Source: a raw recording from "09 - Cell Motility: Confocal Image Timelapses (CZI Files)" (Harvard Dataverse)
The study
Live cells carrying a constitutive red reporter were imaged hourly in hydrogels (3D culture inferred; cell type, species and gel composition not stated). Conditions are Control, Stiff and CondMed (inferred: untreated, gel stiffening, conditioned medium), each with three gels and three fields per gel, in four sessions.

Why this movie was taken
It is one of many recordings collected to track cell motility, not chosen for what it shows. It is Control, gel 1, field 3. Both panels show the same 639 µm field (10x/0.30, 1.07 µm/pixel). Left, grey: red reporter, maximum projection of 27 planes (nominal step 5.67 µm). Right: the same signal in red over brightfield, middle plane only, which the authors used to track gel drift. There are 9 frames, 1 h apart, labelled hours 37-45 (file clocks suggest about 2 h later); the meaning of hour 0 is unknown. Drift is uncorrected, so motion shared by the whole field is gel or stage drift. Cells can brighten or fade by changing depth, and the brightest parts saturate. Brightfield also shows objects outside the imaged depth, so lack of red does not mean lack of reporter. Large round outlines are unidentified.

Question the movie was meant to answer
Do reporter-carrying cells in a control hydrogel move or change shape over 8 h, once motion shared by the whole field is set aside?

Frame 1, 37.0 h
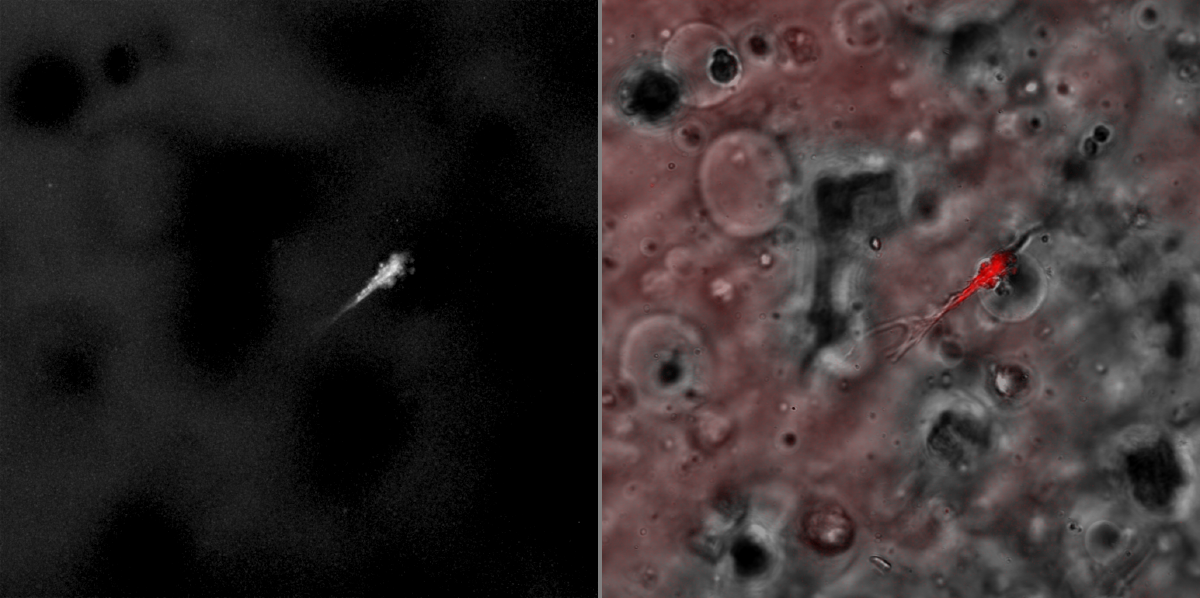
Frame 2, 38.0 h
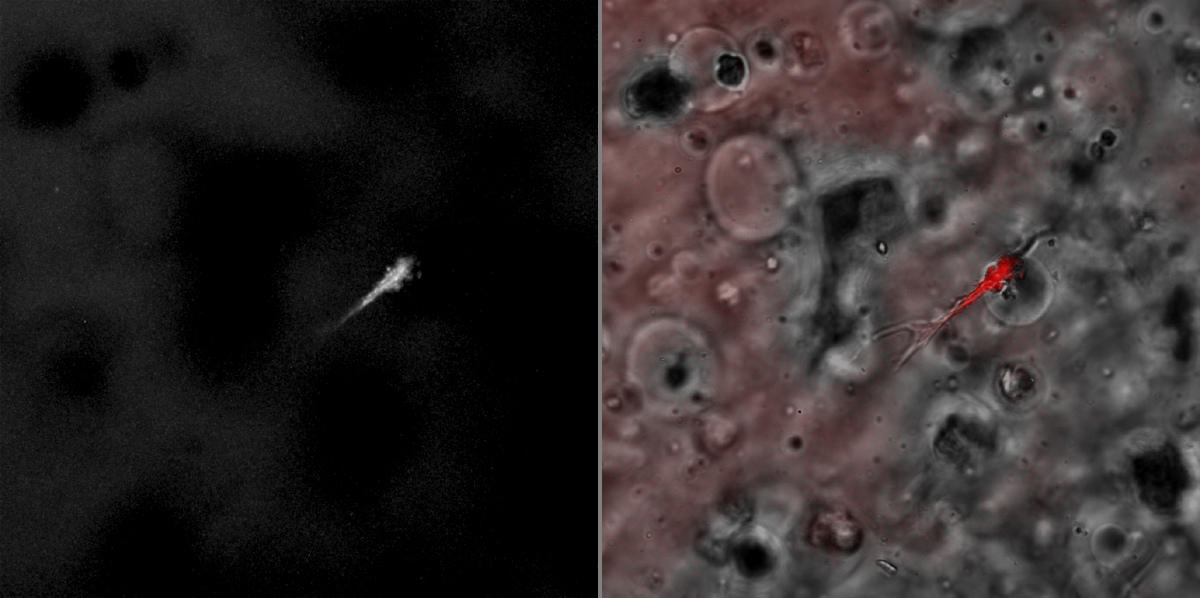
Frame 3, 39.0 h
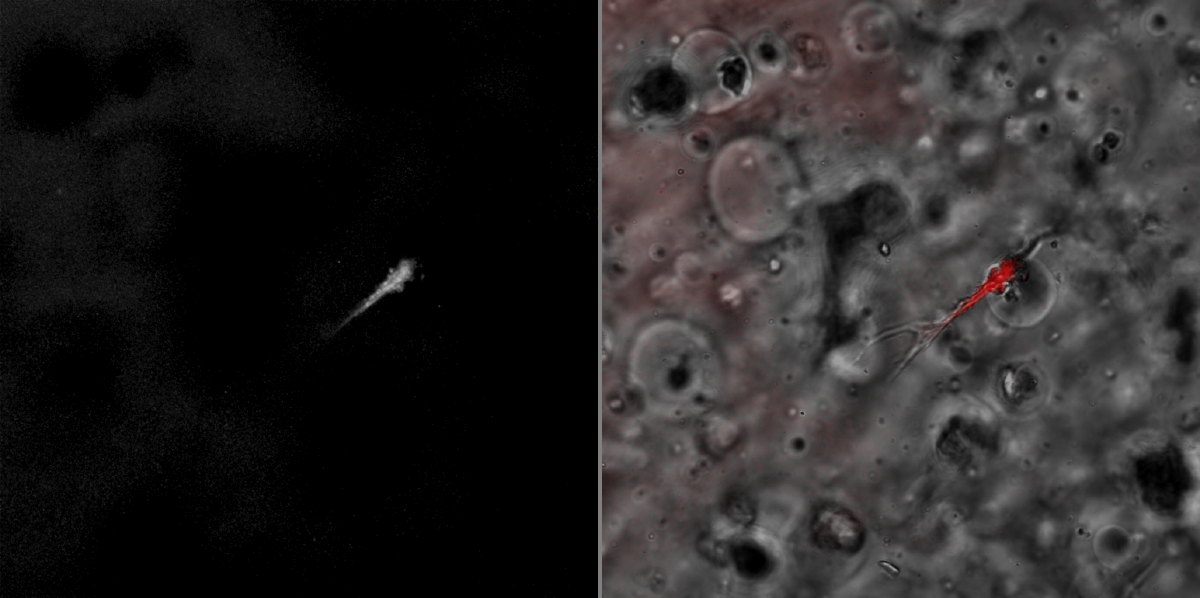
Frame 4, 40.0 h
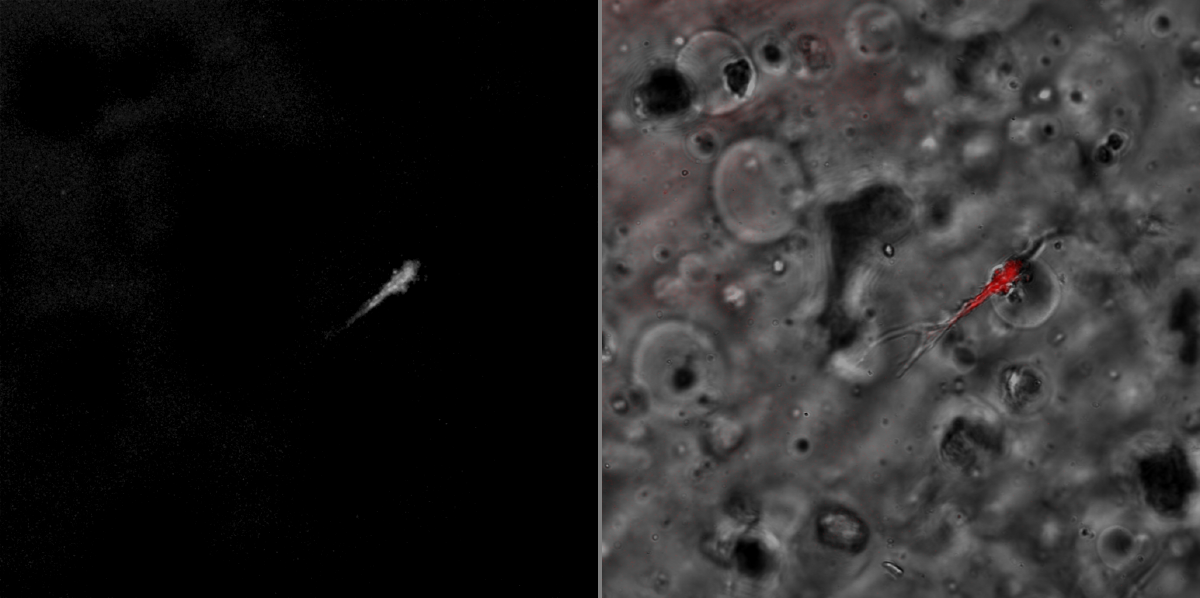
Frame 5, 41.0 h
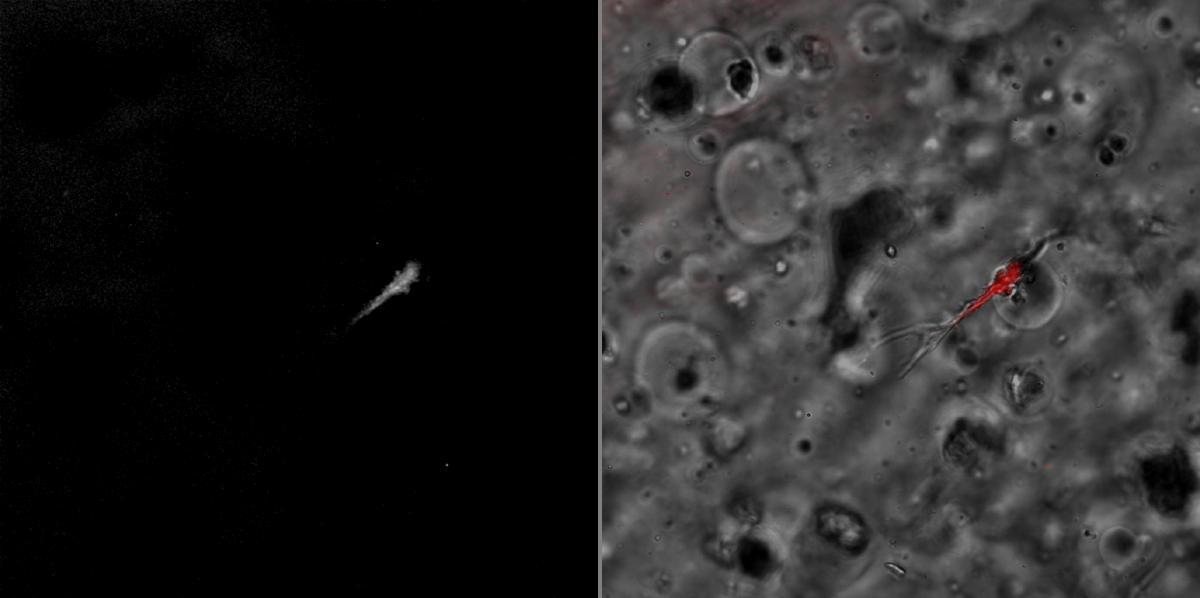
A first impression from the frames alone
Dark mass reshapes steadily and sends an arm to a neighbouring dark spot. Seen: the mass changes from a broad block-topped form to a slanted, roughly triangular one, and from about 42 h a dark arm joins it to a spot that was separate earlier. The shadow it casts in the red haze also differs between 37 and 45 h, so the change is not confined to one brightfield channel. Particles next to it stay put. Inference: a multicellular cluster or spreading cells outside the imaged depth, or a bubble, fold or gel void changing shape or depth. It is the largest change relative to the gel in the movie and no background fact explains it.

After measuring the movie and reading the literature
Dark out-of-focus body reshapes and grows an arm
In one gel, one large dark out-of-focus body pulled back its top corner and grew an arm past a nearby spot over eight hours; it is probably living cells outside the imaged depth, but what it is and whether it touches the spot could not be tested.

What cannot be tested comes first. This movie has no brightfield z-stack, nuclear stain or other session, so whether the dark mass is cells, how deep it lies and whether its arm touches the neighbouring spot stay open. The red shadow, offered as second proof, came out against the claim: its top edge moves 20 pixels from first to last frame, but only 4 between frames 2 and 8, and 14 in the final hour when the brightfield edge hardly moves. The haze dims mid-session in all six movies, so shadow outlines follow brightness.

What is seen is one body, in one field, changing shape. After shared drift is removed, particles beside it stay within a pixel. Its upper left corner retreats 41 pixels, about 44 um, in eight hours; the region below fills in; an arm appears from about 40-41 h and is dark by 42-44 h. Area is roughly constant from 38 h. Asked whether blur and shift could turn the first frame into the last, with the same test on all 11 interior dark bodies, the mass fits worst (0.60; the others 0.72-0.99). Among 37 such bodies in five usable movies, only it and one in conditioned medium fall below 0.70.

Several measurements limit this. In the drift-quiet half, frames 5-9, the mass fits at 0.85 and overlaps by 0.65, which is not exceptional: five of ten other bodies overlap less. About half of the corner's retreat happened while the gel drifted. Six of 18 dark objects overlap below 0.5 between first and last frame, so dark objects here often move or change. Refocusing through a tall static object keeps about 12%.

The best inference is living cells outside the imaged depth or without visible reporter, about 70%. The rate is cell-like and the lower end stays anchored. A second dark body in the field is displaced about 117 um, though its identity is assumed across one 36-pixel jump. A bubble, fold or debris keeps about 15%, given straight edges and no red signal. Brightfield is a single plane, so no projection made the change, but blurred objects at different depths overlap in it, and the apparent joining may be only that.

The record does not mention it, and no paper was found. Protrusion-led merging of clusters (PMC10483614) and protrusion with rear release in synthetic gels within hours (PMC3857815) are published. What remains is one unidentified instance of a known kind. Arm growth towards a neighbour repeated in 0 of 5 other movies.

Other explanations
1. Bubble, fold, void or loose debris changing shape or swinging, about 15%. For: block-like edges, fringes, no fluorescence. Against: neighbouring gel texture is not displaced, one end stays pinned, a thin arm grows over hours. Not excluded.
2. Refocusing through a static tall object at another depth, about 12%. For: brightfield is one plane, z drift is not recorded, about half of the top-edge retreat happens while xy drifts, and the frames 5-9 fit is 0.85 with blur plus a 4 px shift. Against: sharpness varies by only about 7%; out-of-focus bodies such as the right blob and chopped blob keep r 0.97-0.99; a vacated corner plus a new arm is not reproduced by blur and shift (0.60-0.74, frames 1 or 2 to 9). That model does not simulate a thick object's other cross-sections.
3. Two cells at different depths overlapping in projection: a version of the main explanation; it would remove 'joins'. Not separable.
4. Illumination or display change, below 3% for brightfield: brightfield mean stays 67-73 while red haze falls and then rises in all six movies. This does undermine the shadow evidence.
Projection: brightfield is a single middle plane, so no maximum projection or averaging made this change, but it still superposes blurred objects from all depths; the arm meeting the spot could be that superposition. The red shadow comes from a maximum projection with clipped haze and could be produced by brightness.

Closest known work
Nearest: PMC10483614 (passages opened). Tumour cell clusters in Matrigel coalesce by actin-rich protrusions and multicellular outgrowths towards neighbouring aggregates. Same: a body appears to extend towards a neighbour. Differs: known cancer lines, stained, days, many clusters; here n=1, identity and contact unknown.
PMC3857815 (passages opened): fibroblasts and HT-1080 cells in MMP-degradable PEG gels extend, translocate and release the rear, imaged for 6 h with drift subtracted from a non-cellular feature. Same: timescale, gel, protrusion and release. Differs: identified single cells.
PMC6829236 (passages opened): 3T3 aggregation and C2C12 connection in dextran gels over days; day-by-day images in the passages read.
PMC5575316 (passages opened): multicellular endothelial sprouting set by matrix crosslinking.
Left as new: only this single unidentified instance; no new principle.

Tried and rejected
- Red shadow as independent proof: rejected, wrong in timing and within controls for frames 2 to 8.
- Rigid motion: best translation overlap 0.45, similarity 0.53; frame 1 mask lacks the leg, so these are biased low.
- First blur-plus-shift search hit its limit (dy -18) and used chosen controls; repeated with a 50 px range on every interior dark body.
- 'Largest change in the movie': largest bright patch in the residual map and worst frame 1-9 fit, but another dark body is displaced farther and several objects overlap as little.
- Growth in area: rejected, threshold effect in frame 1.
- 'All other out-of-focus bodies are static': rejected by checks.
- First run of the registration script failed on an import.

